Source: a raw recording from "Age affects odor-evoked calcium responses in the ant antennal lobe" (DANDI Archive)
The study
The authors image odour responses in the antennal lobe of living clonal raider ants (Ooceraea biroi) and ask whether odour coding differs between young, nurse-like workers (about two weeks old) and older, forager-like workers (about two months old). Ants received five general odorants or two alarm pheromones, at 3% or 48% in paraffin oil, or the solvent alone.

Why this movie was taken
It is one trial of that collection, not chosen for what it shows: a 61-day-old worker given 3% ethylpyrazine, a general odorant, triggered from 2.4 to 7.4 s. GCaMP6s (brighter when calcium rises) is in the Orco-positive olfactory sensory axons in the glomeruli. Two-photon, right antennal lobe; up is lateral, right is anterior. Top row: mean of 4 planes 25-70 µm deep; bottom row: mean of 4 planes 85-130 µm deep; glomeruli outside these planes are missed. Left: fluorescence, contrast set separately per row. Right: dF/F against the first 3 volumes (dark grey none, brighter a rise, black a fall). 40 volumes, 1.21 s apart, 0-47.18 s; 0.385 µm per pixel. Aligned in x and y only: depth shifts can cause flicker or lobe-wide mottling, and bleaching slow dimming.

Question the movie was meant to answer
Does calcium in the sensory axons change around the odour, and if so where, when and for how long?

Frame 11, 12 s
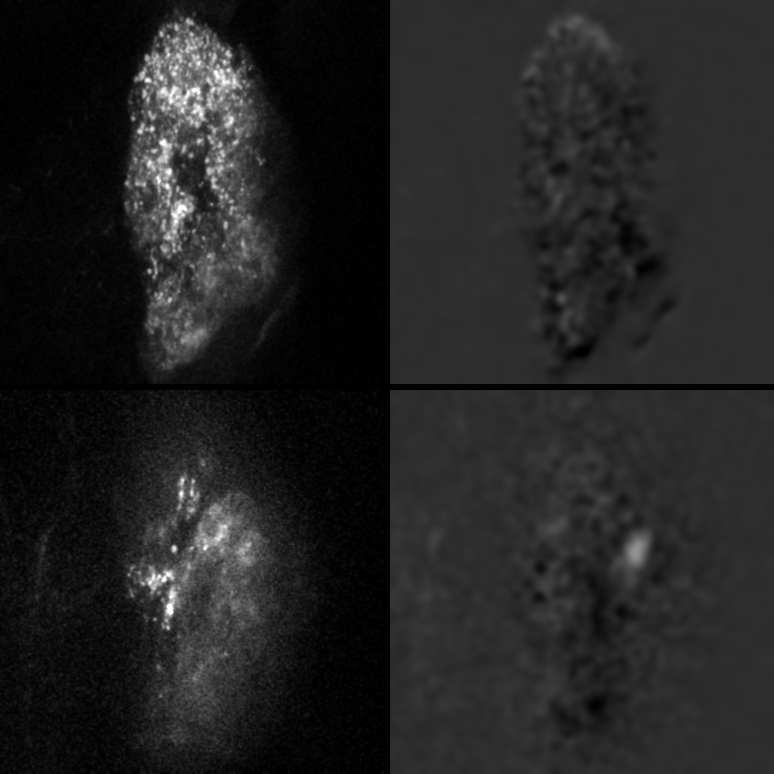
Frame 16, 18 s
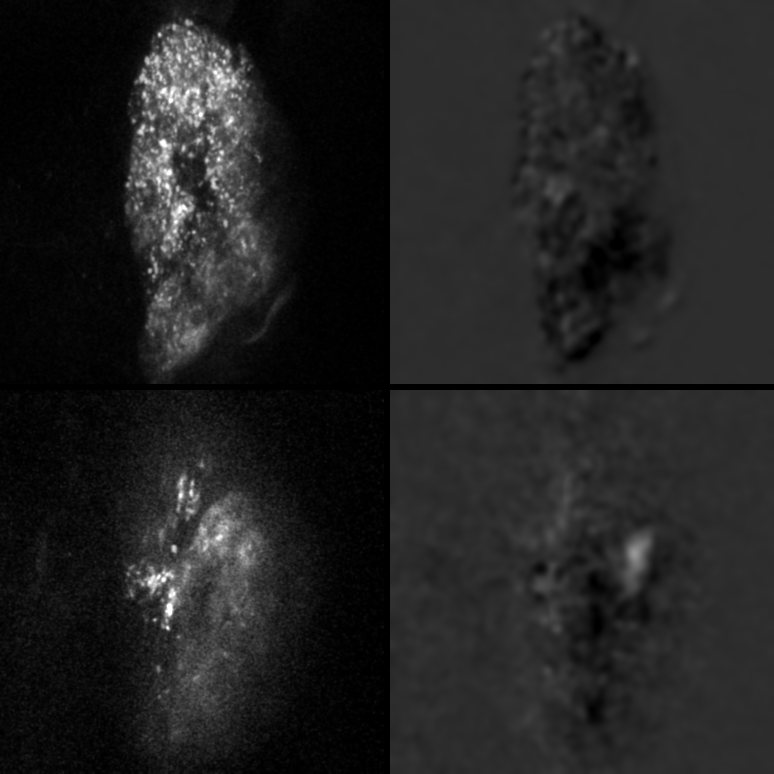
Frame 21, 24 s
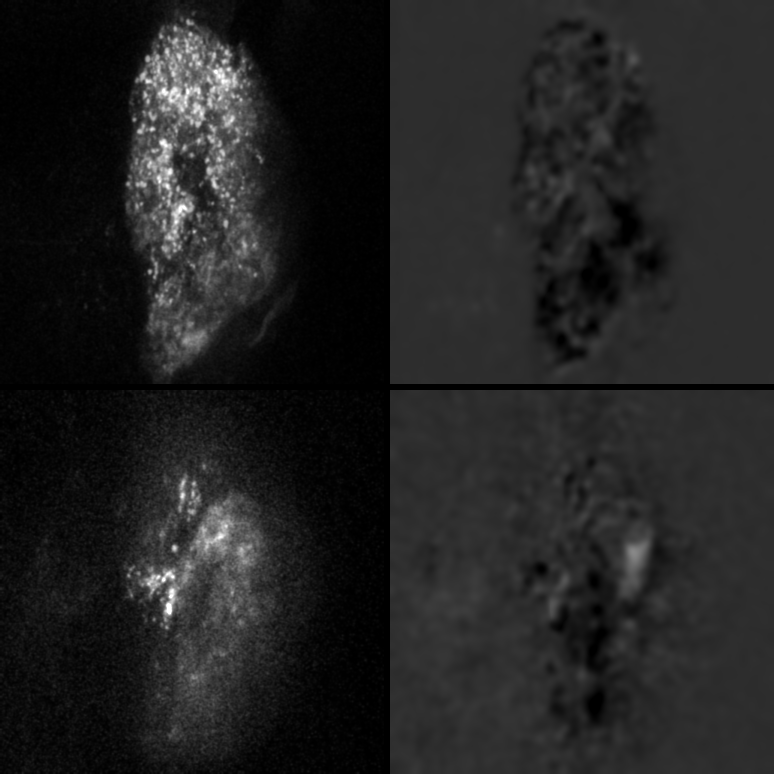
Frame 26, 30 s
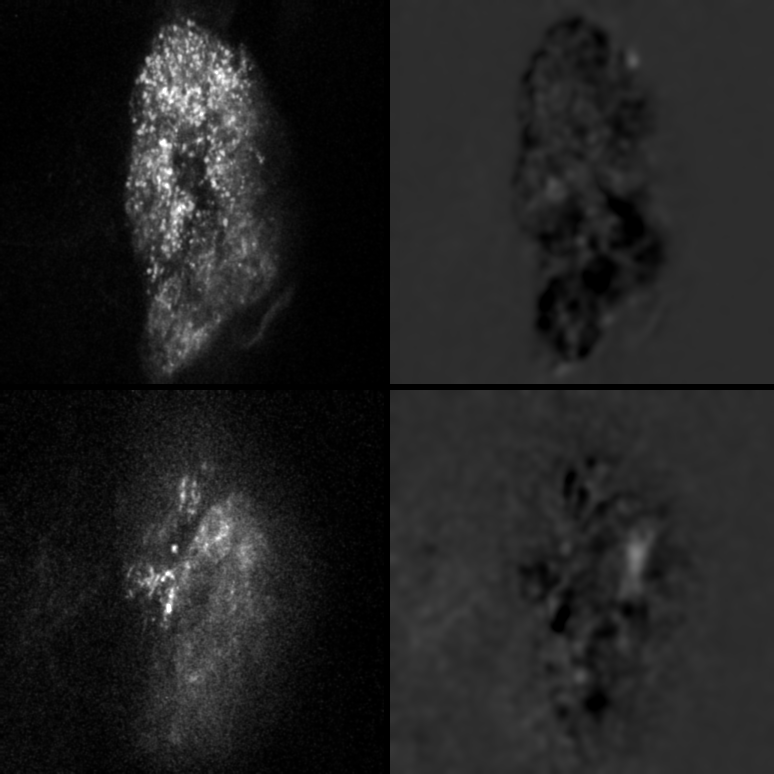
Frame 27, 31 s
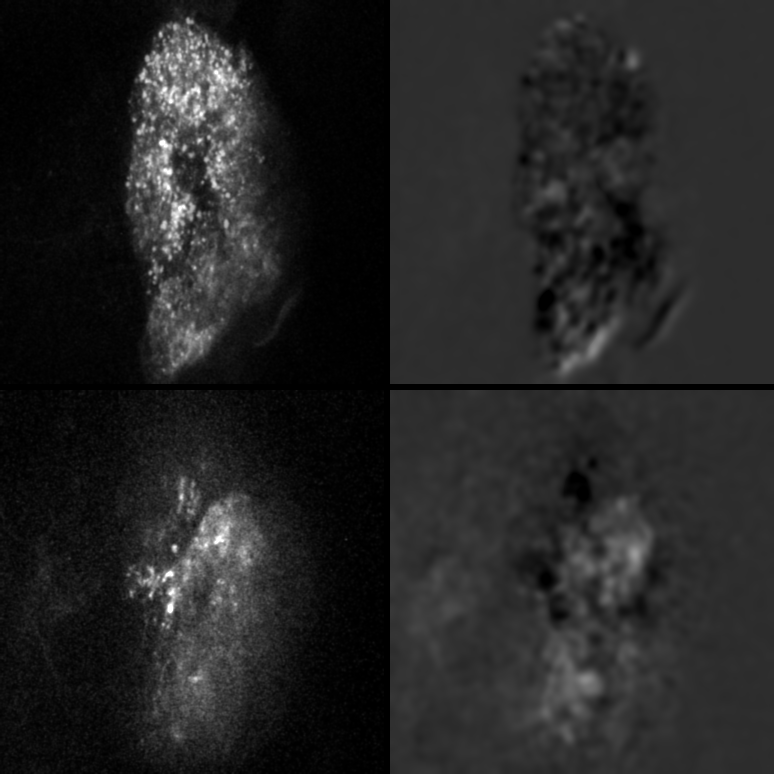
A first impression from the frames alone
Sensory axons of one glomerulus raise calcium mostly after a weak ethylpyrazine pulse and hold it for over 20 s. Seen: the patch is faint at 8 s, clear at 10-12 s, strongest near 13 s and still distinct at 30 s. It holds its place while the surrounding deep neuropil is at or below baseline and while the lateral strands dim and recover. Known: GCaMP6s reports within about a second and usually fades within seconds, so neither lag nor leftover indicator signal explains this easily. Notes: a second trial of this ant shows the same site and delay, and a propionic acid trial does not. Inference: an offset or slow-onset response, odour retained at the sensilla, or slow terminal calcium clearance. One input that outlasts the stimulus this long could carry odour history.

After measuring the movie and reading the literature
Weak odour drives one glomerulus late and long
In one older ant, the smell-sensing nerve endings of one spot in the brain brighten at about the end of a weak 5-second odour pulse and stay bright for about 20 seconds, in 2 of 2 trials; whether the nerve cells or lingering odour cause the delay and persistence was not tested.

What was not tested comes first: no odour trace at the antenna, no second pulse length, no solvent movie and no spikes were available, so the cause of the delay and persistence is open.

What is seen holds in 2 of 2 ethylpyrazine trials of one ant. One glomerulus-sized patch in the deep lobe stays at baseline while the weak pulse is nominally on (2.4-7.4 s), crosses five baseline SDs at 8.5 s, reaches half height at 9.2-9.5 s and holds about +0.5 to +0.6 dF/F for about 18-20 s. None of 150 random discs elsewhere behaves alike in either trial. It is absent in the single propionic acid trial of this ant, where the site is still in plane. That supports odour selectivity and argues against airflow. In two other ants given the same odour, one has a late, long response at another site and one has no deep spot, so the same glomerulus is not shown in a second ant.

Several measurements go against the first reading or mine. The peak near 13 s is a plateau with shared flicker. After about 31 s (about 27 s in the second trial) the whole lobe brightens, so later persistence is unsure. Each row averages four planes and depth motion is uncorrected; components from the rest of the lobe fit over 80% of the patch's time course, though they fit an artificial ramp as well. A speck outside the lobe also brightens in one trial. Depth drift is therefore kept as a rival at about 7%.

The leading account (about 60%, inferred) is a weak odour arriving slowly and lingering, plus slow calcium decay. The authors treat late signals as normal: baseline frames 1-5, peak frames 9-14, which is after the pulse, and a stated 3 s delay. Strong isopropanol in another ant is fast (half-rise 3.6-6.0 s) and fades slowly, so air transit alone is not the cause of the lag. Persistent receptor activity is the main rival (about 20%); a true offset response is less likely (about 7%).

The source paper counts glomeruli for ethylpyrazine and plots time courses for six other glomeruli at 48%. The nearest known work opened, in fly sensory axons with controlled pulses, already reports off and prolonged responses (PMC5960692). What is left as new is a repeatable, odour-selective case in one glomerulus of one ant. A detector at the antenna, solvent trials and varied pulse lengths would decide it.

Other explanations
1. Persistent receptor activity (odour retained in the sensillum, slow unbinding, continued spiking): about 20%. For: site-selective, 2 of 2 trials. Against: cannot be told from lingering odour.
2. True offset response: about 7%. For: 5 SD onset at 8.5 s, just after nominal pulse end at 7.4 s, in both trials. Against: one pulse length; no dip during the pulse; ant C starts 2.4 s later; a 3 s delay plus transit could place onset inside the pulse.
3. Slow terminal calcium clearance or GCaMP6s kinetics alone: about 5%. It cannot give the lag, and a flat plateau from 11 to 28 s is not a decay.
4. Depth drift or projection artefact: about 7%. For: each row averages 4 planes 15 um apart and depth motion was not corrected, so a bright structure moving into a plane could brighten; time course alone does not exclude it; the site is about twice as bright as the lobe median at rest. Against: one compact site, 0 of 150 discs alike in either trial, no lobe-wide image jump at the rise, same latency twice, absent with propionic acid although that movie drifts too.
5. Solvent, air-flow or mechanical response: about 1%. Absent in 1 propionic acid trial with the same flow; the authors checked paraffin oil in each ant.

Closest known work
Nearest opened: PMC5960692 (opened, parts): fly sensory axon calcium after 10 s odours with near-rectangular, PID-checked pulses; on, off and prolonged responses with medians 25, 44 and 27%. So late and prolonged sensory-axon responses are known with a controlled stimulus. Differs: fly, older indicator, most positive responses back to baseline within 20 s, and the post-odour pattern across glomeruli was neither odour-specific nor reproducible. Left as new: one ant glomerulus where it repeats (2 of 2) and is absent with one other odour (0 of 1).
PMC11265976 (opened): same data; late peak windows and one slow-declining response (3-hexanone, PGb). Differs: other odour, other glomerulus, 48%.
PMC4994068 (abstract only): sustained peripheral responses of fly sensory neurons to strong pulses.
PMC2841603 (abstract only): odour calcium imaging in Camponotus ants.
PMC13066794 (abstract only): persistent post-odour activity in locust antennal lobe and mouse bulb.
The group's earlier 2023 ant imaging paper was sought but not found in the open collection.

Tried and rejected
Lateral drift, saturation, bleaching and display scaling as the source of the patch: rejected. 'Strongest near 13 s': rejected, plateau. The mask from trial 595 gives the same time course in the main movie. Excluding depth drift by regressing on the rest of the lobe: inconclusive, since the components fit any slow ramp; spatial and step tests were used instead. Peak search in rec_16038157 deep and rec_16047793 deep landed on specks outside the lobe; discarded. In trial 595 a bright speck outside the lobe also rises in a sustained way from 8.5 s (+0.2 to 0.35): unexplained, and a caution about drift. The 5 SD test failed on rec_16047001; half-rise with flicker volumes excluded was used. Ant C's main site is not matched to this glomerulus; a weak anterolateral site there (onset 9.7 s, about +0.3) might be homologous.

